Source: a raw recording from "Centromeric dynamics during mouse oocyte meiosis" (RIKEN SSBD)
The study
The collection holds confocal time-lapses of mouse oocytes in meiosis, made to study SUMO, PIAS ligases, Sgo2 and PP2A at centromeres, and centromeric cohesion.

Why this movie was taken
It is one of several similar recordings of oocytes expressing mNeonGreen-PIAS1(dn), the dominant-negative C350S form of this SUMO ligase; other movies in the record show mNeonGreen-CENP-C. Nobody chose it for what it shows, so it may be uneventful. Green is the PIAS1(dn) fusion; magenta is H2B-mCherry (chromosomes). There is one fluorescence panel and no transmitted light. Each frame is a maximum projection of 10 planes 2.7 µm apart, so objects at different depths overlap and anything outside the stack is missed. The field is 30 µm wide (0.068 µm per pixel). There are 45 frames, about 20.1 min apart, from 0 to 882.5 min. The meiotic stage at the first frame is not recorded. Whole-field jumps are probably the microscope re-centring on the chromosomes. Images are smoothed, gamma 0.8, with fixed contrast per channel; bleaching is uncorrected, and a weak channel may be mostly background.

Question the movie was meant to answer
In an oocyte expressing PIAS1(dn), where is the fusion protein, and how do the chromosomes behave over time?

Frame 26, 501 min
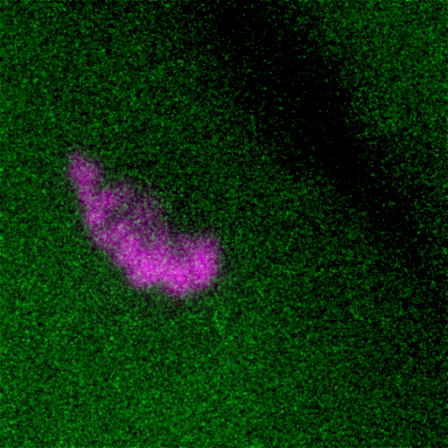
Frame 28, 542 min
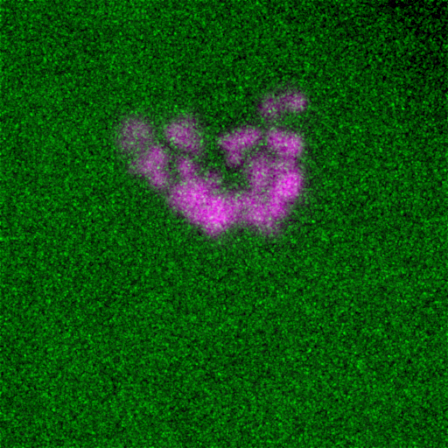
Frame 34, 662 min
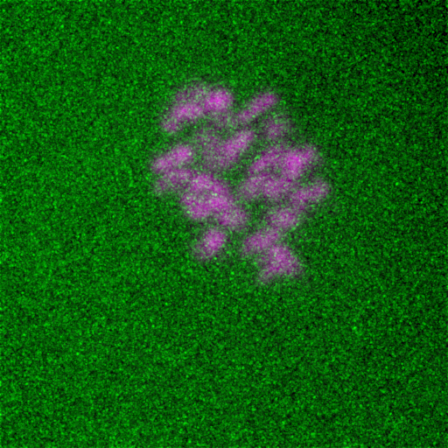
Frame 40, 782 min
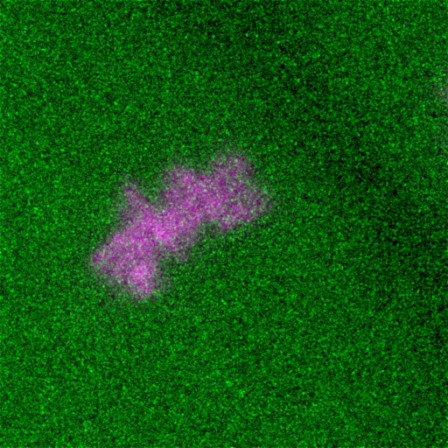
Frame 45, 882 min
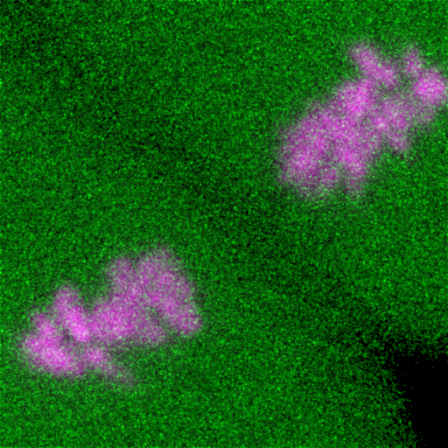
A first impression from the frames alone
Meiosis I seems to give two large sister cells, each with condensed chromosomes in a plate-like group. Seen: before anaphase the spindle axis runs roughly parallel to the cell edge with no protrusion (421-461 min). A haze-poor cleft lies beside the tracked set at 501 min. By 802-882 min a second condensed set lies about 21 µm away in broad cytoplasm with nearly the same PIAS1(dn) haze, and it gathers into a band. Known: a polar body is normally small, because the spindle migrates to the cortex before anaphase. Inference: the spindle did not reach or protrude into the cortex, so the furrow cut the cell more equally and left enough cytoplasm on both sides for a second spindle. It is unknown whether PIAS1(dn), handling or chance caused this, and the 30 µm field does not show whole-cell sizes.

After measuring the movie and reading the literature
An egg cell that may have split evenly
One of five mouse egg cells seen dividing may have made a large second cell instead of a small polar body, an outcome already filmed in untreated eggs, but whole cells are out of view and the split may be incomplete.

Three tests that this claim needs cannot be run on the movie: cell volumes, completion of cytokinesis, and spindle direction in depth. The field is 30 µm wide, the images are projections, and there is no membrane or spindle marker.

A mouse oocyte normally ends meiosis I with a tiny polar body. In one of five dividing oocytes examined, this one, the outcome looks different. A single chromosome group at 461 min becomes two sets about 30 µm apart at 481 min, with a dim band between them and no protruding lobe. At 501 min a near-empty cleft lies between the halves (trough 1-3, flanks roughly 20-38). When the second set returns to view at 802-882 min it is still condensed, 22-23 µm away.

The most informative measurement is the soluble PIAS1(dn) haze. In 5 of 5 late frames it is 94-99% as bright around the second set as around the tracked one (91-102% over nine settings), and both brightened with time. In sister movie L32, which pushed out a lobe, the polar body stays near 30 while the oocyte climbs to 91. So this compartment does not behave like the L32 polar body.

Several results go against a confident reading. Haze measures concentration, not volume, and just after anaphase it does not separate the cases (L37: 24.4 vs 23.9). The straight cleft is not diagnostic, because L32 is also nearly flat in two frames. The cleft lightened from near background to 45-54 against 66-77, which projection overlap, tilt or a regressing furrow could produce. A polar body clipped by the field also remains possible.

The proposed cause needs correcting. The chromosomes were 11.6-12.7 µm from the cortex, about as in L32 and L37, so the spindle had not obviously failed to arrive. In projection it was oblique rather than clearly parallel. A tilted cortical spindle that does not protrude fits better, but that is inference.

Wei et al. filmed this outcome in untreated oocytes (PMC6168559), and raised cAMP or DMSO also gives two-cell-like divisions. What is left as new is one probable example in a PIAS1(dn) oocyte. It did not repeat: L32 and CENP-C L21 divided unequally, L37 and L5 probably did, and L36 did not divide. A PIAS1(dn) effect is unsupported. The source paper was not found in the open collection. Verdict: probably an ordinary, known kind of near-symmetric division; completion and sizes untested.

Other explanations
1) Symmetric furrow with incomplete or regressing cytokinesis. For: cleft trough 1-3 at 501 min but 45-54 at 802-882 min; shared cytoplasm would equalise haze. Against: cleft and outer notch persist to 882 min; tilt or overlap in a 10-plane projection also lightens a cleft. About 0.2. 2) Ordinary or moderately large polar body cut by the field and projection. For: only a size lower bound; straightness not decisive. Against: late haze ratio and brightening unlike L32. About 0.15. 3) Central spindle that failed to reach the cortex, the first reader's cause. Against: chromosomes 11.6-12.7 µm from the imaged edge, against 10.2-11.8 µm in L32 and L37. About 0.1 as mechanism; depth unknown. 4) Neighbouring oocyte. Against: two sets appear in one cytoplasm within one 20 min interval; but the second set is out of view for most of frames 26-40, so its identity is inferred. About 0.01. 5) Caused by PIAS1(dn). Against: L32, and probably L37, divided unequally. About 0.05. 6) Compression or handling immobilising the spindle; gives almost identical cleavage per Wei et al.. Not testable.

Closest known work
NEAREST, PMC6168559 (Wei et al. 2018; opened passages): SAME - in untreated mouse oocytes, cortical non-perpendicular spindles that do not migrate or protrude after anaphase onset cleave near-symmetrically (Fig. 8d; near-side furrowing n = 11); compression gives almost the same. DIFFERS - no PIAS1(dn); spindle and membrane followed directly. Left as new here: only one probable example in a PIAS1(dn) oocyte. PMC3256179 (Chen et al. 2012; opened passages): SAME - '2-cell' meiosis I, also symmetric furrows that regress. DIFFERS - IBMX/dbcAMP with central chromosomes; none in controls. PMC4074394 (Zhou et al. 2014; opened passages): SAME - 2-cell-like MII oocytes, both halves extruding second polar bodies after sperm injection. DIFFERS - caused by 2-4% DMSO with unmigrated spindle. PMC8962687, PMC11095938 (abstracts only): large polar bodies after loss of actin regulators. PMC4616058, PMC11496499 (abstracts only): SUMO in oocytes, spindle defects; symmetric division not mentioned in the openings seen.

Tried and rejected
Cleft straightness as evidence of equal cells: failed its control, since L32 is also nearly flat in 2 of 6 frames. Circle fits as a size estimate: 24-28 µm in the undivided main oocyte, 18-26 µm in L37 after division, mostly 35-49 µm in L32, with residuals up to 26 px; unusable. Notch angle: unstable between frames. Frame 40 cleft fit, rms 18 px. Fixed-box haze in the L32 polar body fell partly outside the cell; replaced by rings. One literature search was refused because the quota was used.

